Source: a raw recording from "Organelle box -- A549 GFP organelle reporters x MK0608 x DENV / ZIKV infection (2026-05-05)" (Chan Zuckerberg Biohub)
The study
Live A549 human lung adenocarcinoma cells carrying one GFP organelle marker and one mCherry virus reporter are imaged in 3D every 6 h, with or without dengue or Zika virus, and with MK-0608 (an inhibitor of viral genome replication) or its solvent DMSO.

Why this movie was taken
It is one field of well F3, uninfected with 30 µM MK-0608, a drug-only control. Companion movies show other F3 fields, uninfected cells in DMSO (F2) and Zika-infected cells in DMSO (F4). Top left: GFP-TOMM20, mitochondrial outer membrane (maximum projection, perhaps not the whole cell depth). Top right: label-free phase, one plane. Bottom left: mCherry pAL17, a Zika translocation sensor; from general knowledge, such sensors are anchored in the endoplasmic reticulum and enter the nucleus when cut by viral protease. Bottom right: merge, GFP green, mCherry magenta. Four frames, at 0, 6, 12 and 18 h after the first; 0.353 µm per pixel. Cells can move, divide or detach unseen between frames. Fluorescence is reduced in size, gamma 0.7, fixed contrast; the brightest parts can saturate. Bleaching, drift and focus are uncorrected.

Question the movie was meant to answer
Without virus but with the drug, do the mitochondria, the sensor's distribution or the cells change over 18 h, and if so how?

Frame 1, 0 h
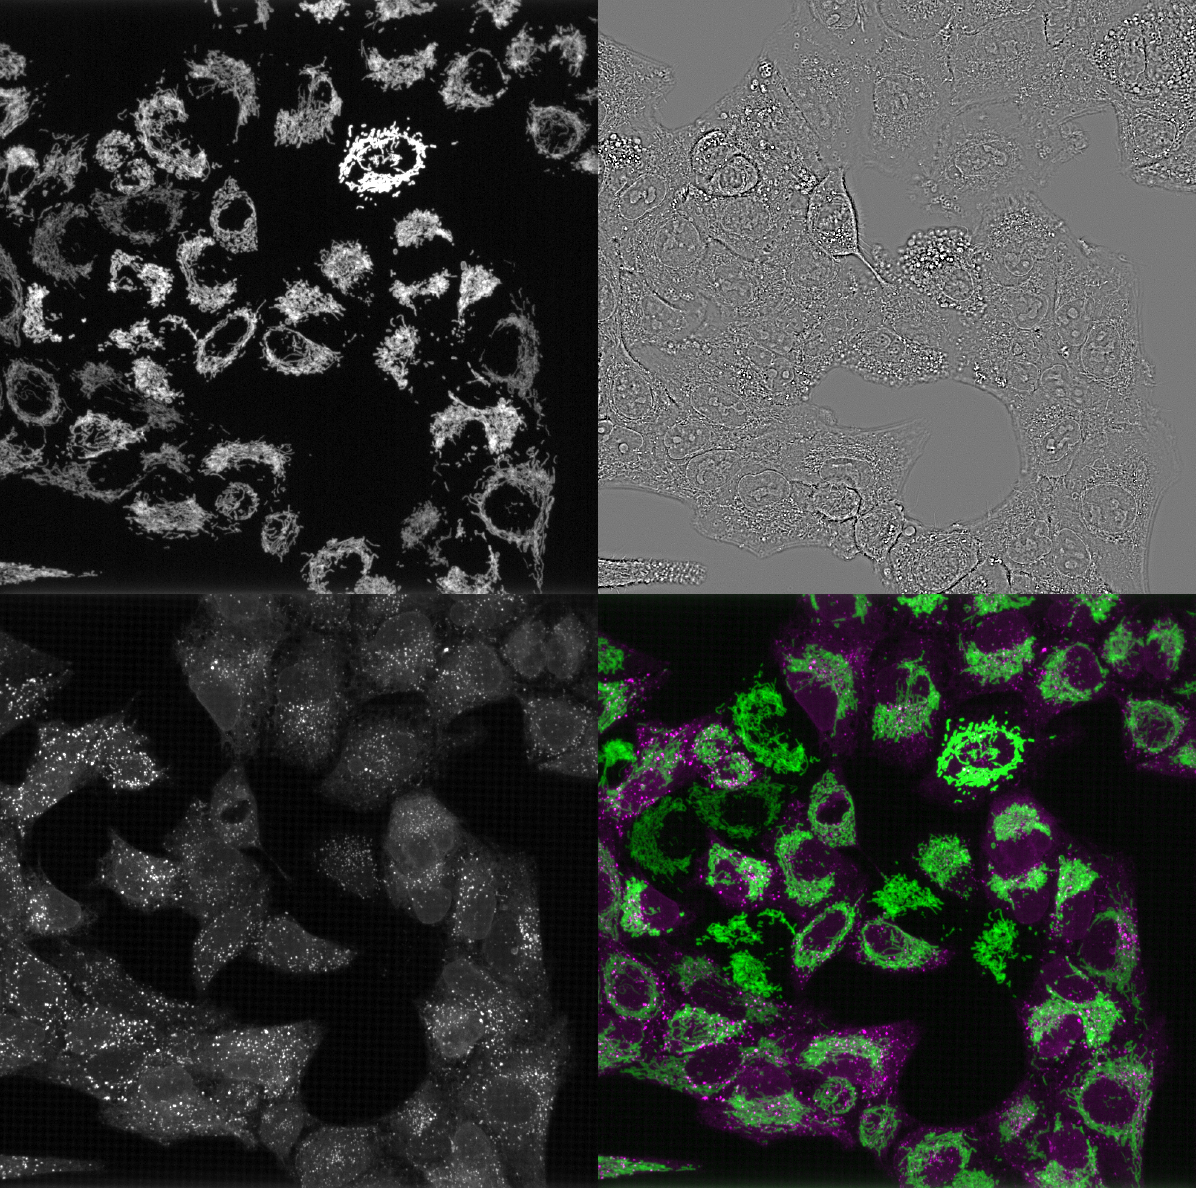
These A549 lung epithelial cells form a loose, spread sheet with open gaps, about a sixth of the field being bare. Their mitochondria make ATP and constantly fuse, divide and travel along microtubules; TOMM20, part of the import receptor on the outer membrane, outlines their shape but does not measure their activity. With no viral protease present, the Zika sensor should stay uncut and outside the nucleus. MK-0608 is a nucleoside analogue that stops viral RNA polymerase. With no virus to block, the field tests its effect on the host; related 2'-C-methyl nucleosides also inhibit mitochondrial RNA polymerase in other work (PMC3499576).

At this first time point most cells look healthy: they are flat and attached, with tubular mitochondria gathered in rings or crescents around the nucleus. One cell has far brighter, thicker-looking and shorter mitochondria, probably from high TOMM20 expression, though saturation exaggerates their width. A few cells are packed with granules in phase, perhaps lipid droplets or vacuoles.

The culture is dividing. One sharply outlined, tailed cell has drawn itself up and is most likely in mitosis: it shows coarse chromosome texture instead of a nuclear rim with nucleoli, and its chromatin shuts the sensor out, leaving a dark hole. Two pairs of small, rounded, touching cells are probably recent daughters. Elsewhere the sensor fills the cytoplasm diffusely and forms many puncta, possibly aggregates or lysosomal mCherry, and some cells carry almost none. Many interphase nuclei already show about as much diffuse sensor as their surroundings, a virus-free baseline against which later frames must be judged.

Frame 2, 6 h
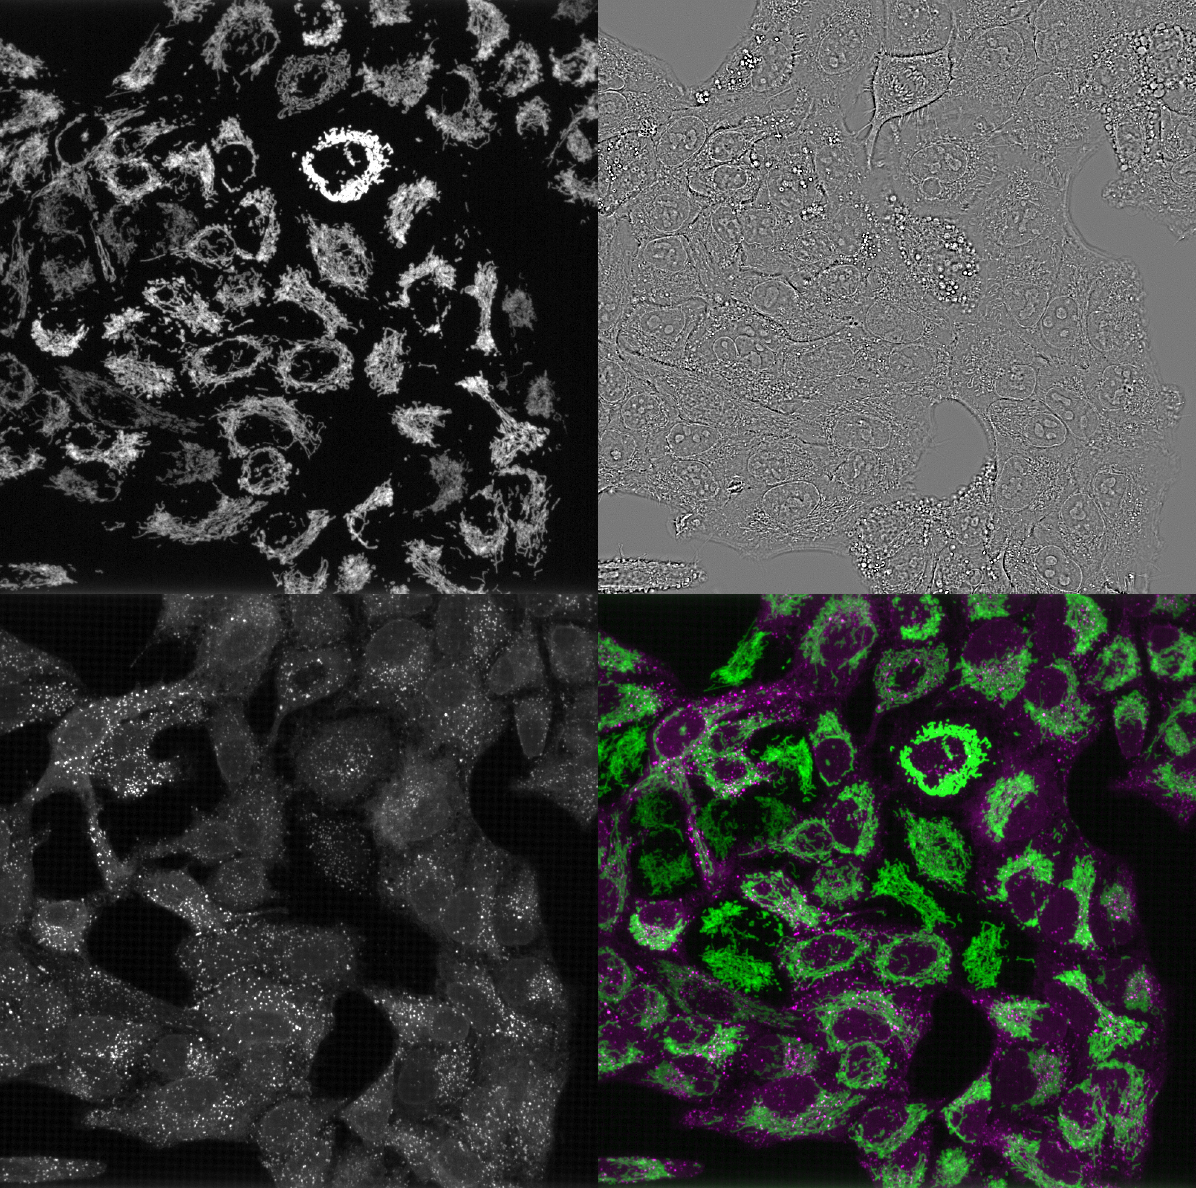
The A549 cells keep migrating and spreading, making the sheet more continuous: the enclosed gap near its lower edge has narrowed from about 1,700 to 400 µm², the upper-central opening is filled, and bare area has halved to about 9% of the field. Crawling, spreading and division could all contribute. Another sharply outlined, tailed cell now stands higher in the sheet. It is most likely a second mitotic cell, since its centre holds chromosome-like texture and excludes the sensor; it is dimmer in TOMM20 and nearly 60 µm from the tailed cell seen before, whose place is now taken by flat neighbours, perhaps its daughters.

Most mitochondria remain tubular, with longer, looser strands in several cells as they spread; there is no general fragmentation after 6 h. In one sensor-rich cell, mitochondria line up within a long process, probably along microtubules. The high-TOMM20 cell still differs: its short mitochondria now form a rounder, cleaner ring, no smaller than before, with fewer lying across the nucleus.

The sensor remains diffuse and punctate, without a clear nuclear shift in interphase cells. Its large dark areas on the left contain cells in phase, so they mark low expression rather than gaps. Granule-filled cells persist, and no widespread rounding or loss suggests drug toxicity.

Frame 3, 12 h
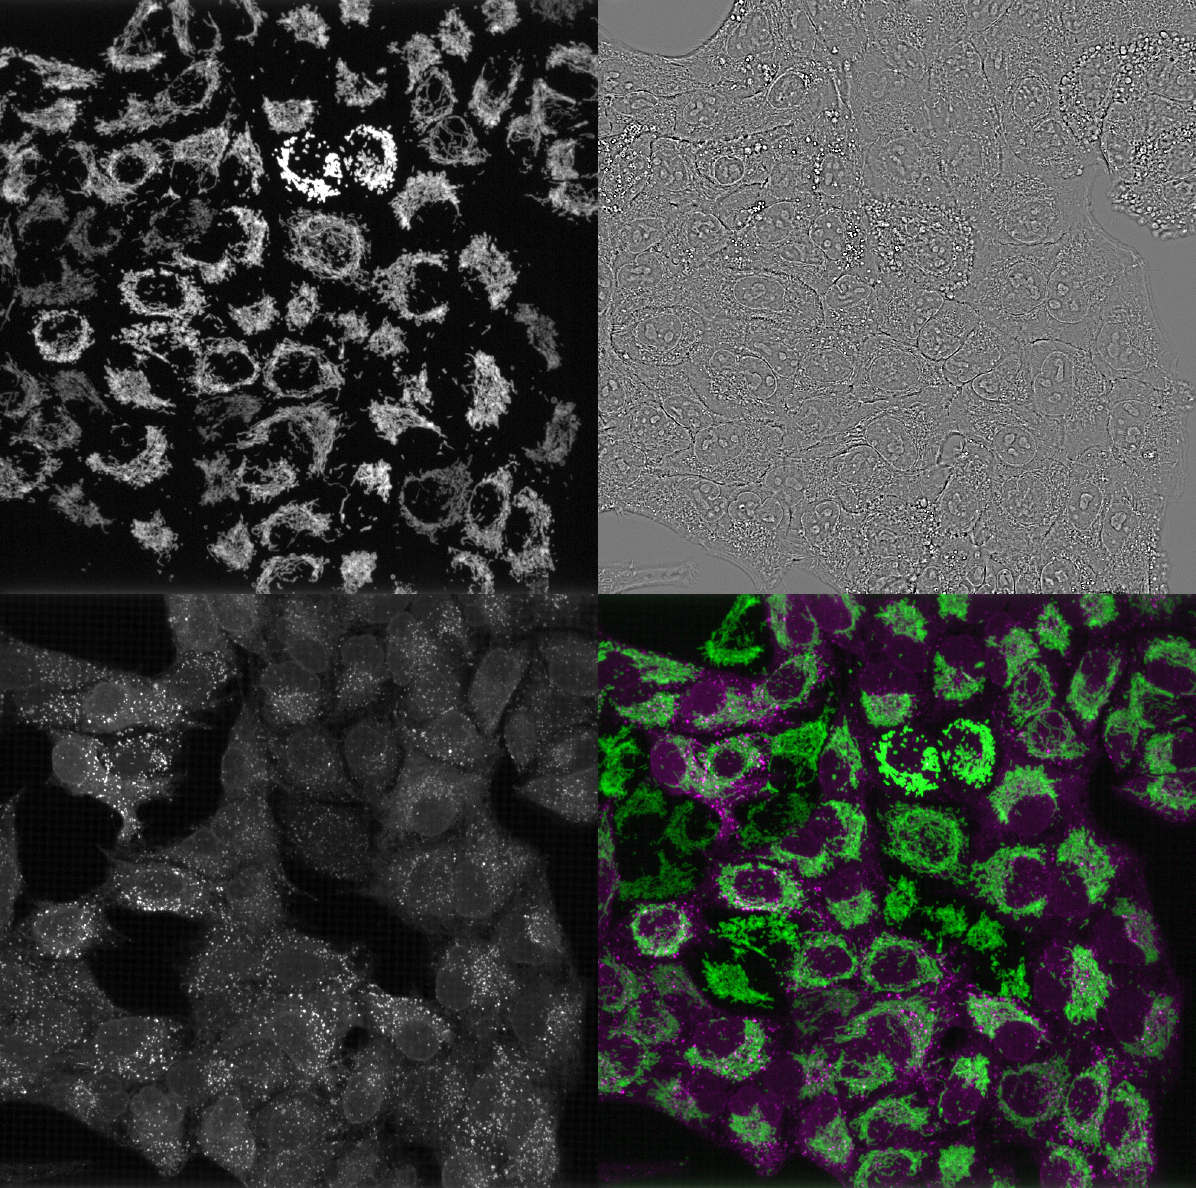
The A549 population still appears to be growing in the drug, with bare area down to about 5% of the field. The high-TOMM20 ring has been replaced by two similarly bright crescents facing each other, each around one nucleus and together covering about as much area as the earlier ring. They are most likely daughters of one division that shared its mitochondria; a binucleate cell is possible, since cytokinesis was not seen. Their mitochondria are now distinct short pieces, so fragmentation persists in this lineage. Nearby, small compact mitochondrial clusters in sensor-poor cells may also belong to recent daughters.

The gap near the sheet's lower edge has almost closed as cells advance and crowd together. Several other cells now hold shorter, denser mitochondria with fewer long strands, although tubules survive in many. Uninfected DMSO fields contain similar compact clusters at this time, so crowding or recent division could explain them without a drug effect.

The sensor keeps its puncta in the cytoplasm. Many nuclei match or slightly exceed their surrounding diffuse signal, as they did at the start; with no viral protease, this is probably background such as free mCherry or overlying cytoplasm. Granule-rich cells persist, without widespread death.

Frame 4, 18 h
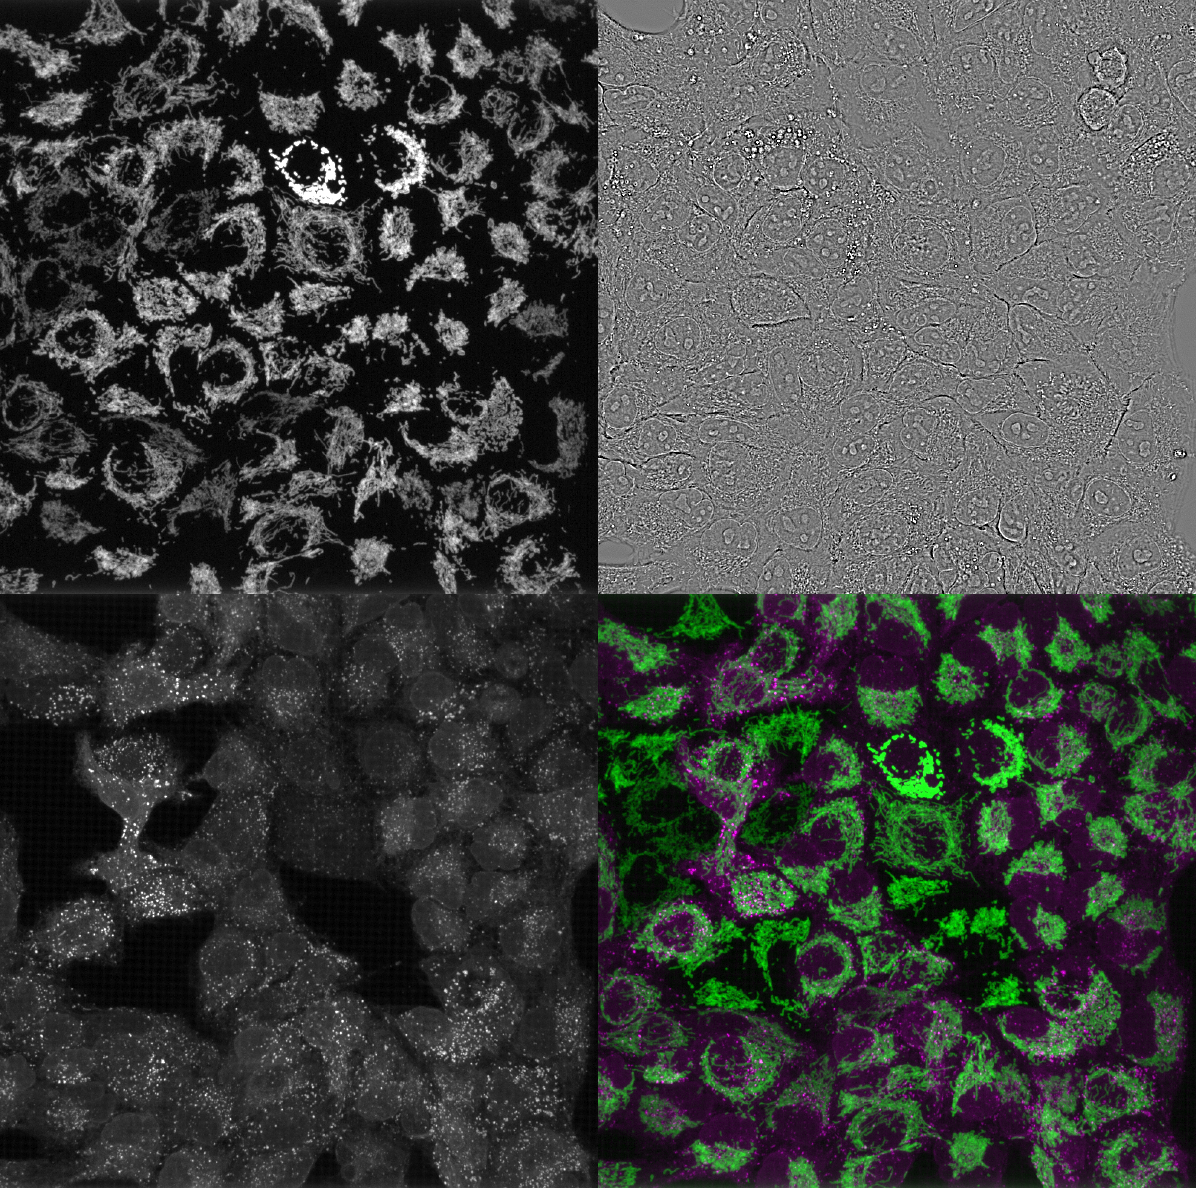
The sheet is now nearly confluent after 18 h in MK-0608: cells have filled almost all remaining gaps, leaving about 1% of the field bare, so the drug has not stopped them spreading. The two high-TOMM20 cells have moved apart, each with mitochondria around its own nucleus, which favours division over a binucleate cell. Their mitochondria are still short, bead-like pieces.

Fragmentation has not become general. The granule-rich cell just below this pair has spread, extending long mitochondrial strands while most of its granules have disappeared from the phase plane, perhaps partly from focus. A cell toward the lower right holds short, dotted mitochondria for a different reason: it is most likely in mitosis, with coarse chromosome texture in place of a nuclear rim and an irregular central patch that excludes the sensor. Mitochondria normally fragment in mitosis so that both daughters receive a share (PMC8595210), so this is not evidence of drug damage.

Two sensor-rich cells now meet through a narrow neck carrying aligned mitochondria. Interphase cells show no clear nuclear gain of sensor. Two adjoining rounded cells near the upper right keep tubular mitochondria and may be sisters just finishing division, although one has a bleb and early death cannot be excluded; widespread death is not visible.

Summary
The A549 cells divide, crawl and spread into a sheet, while their mitochondria are moved along microtubules and remodelled by fusion and fission. From 0 to 18 h in MK-0608, the sheet went from gapped to nearly confluent: bare area fell from about 17% of the field to 9%, 5% and 1%. Migration, spreading and proliferation probably all contributed. Division continued in the drug: probable mitotic cells, whose chromatin excluded the sensor, stood in the sheet at 0, 6 and 18 h, and rounded pairs at 0 h and perhaps 18 h look like new daughters.

Most cells kept tubular mitochondria around the nucleus. Compact clusters with fewer long strands became more common at 12 h, but long networks persisted at 18 h. One high-TOMM20 cell differed: its short mitochondria formed a rounder ring at 6 h, two facing crescents at 12 h and separate perinuclear groups at 18 h, probably in two daughters.

The sensor's puncta stayed cytoplasmic, while its diffuse signal was about as strong over many interphase nuclei as around them from 0 h onward. Widespread cell loss was not seen.

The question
Largely answered for shape and sensor. Cells changed mainly by filling gaps (0 to 18 h), so 30 µM MK-0608 did not visibly stop spreading, mitosis or survival. The share of mitochondrial length in short pieces rose only from about 8% to 9%, as in two uninfected DMSO fields (8 to 9% at first, 10% at the end) and less than in one Zika field (8% to 12%), so compaction needs no drug effect. Some dotted mitochondria were in a mitotic cell, and those of the high-TOMM20 lineage were short from 0 h. Interphase nuclei typically held 1.1 to 1.3 times the surrounding diffuse sensor at all four times, with broad overlap, whereas several nuclei in that Zika field reached 2 to 5 times by 18 h. A few fields of single wells, with different starting densities, cannot exclude small effects. Slower growth, impaired respiration or reduced mitochondrial transcription could also go unseen.

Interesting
1. The high-TOMM20 lineage keeps short mitochondria through a probable division. Excess TOMM20 may disturb fusion, or an already stressed cell may carry both traits; a small round, micronucleus-like body beside the parent's nucleus at 0 and 6 h hints at genome instability. The pattern is clear; the cause is uncertain, and saturation hides fine shape. Titrating TOMM20 with and without drug, an inner-membrane marker and a DNA dye would test this.

2. The granule-rich cell below that lineage loses most granules and about half its sensor puncta, mainly between 12 and 18 h, while its mitochondria spread. It could be using lipid droplets or clearing lysosomes. Its identity is fairly secure, but the link is tentative because focus, bleaching and dilution could contribute. Granules and puncta across the whole field did not fall. Lipid-droplet and lysosome dyes with frequent 3D imaging would test it.

3. The sensor is shut out of mitotic chromatin yet appears over many interphase nuclei without protease. A free mCherry fraction small enough to enter nuclei, or cytoplasm above and below them, could explain the baseline. Confidence in the pattern is fair, in the cause low. Single optical sections with a DNA dye, a protease-dead sensor and a blot for free mCherry would test it.

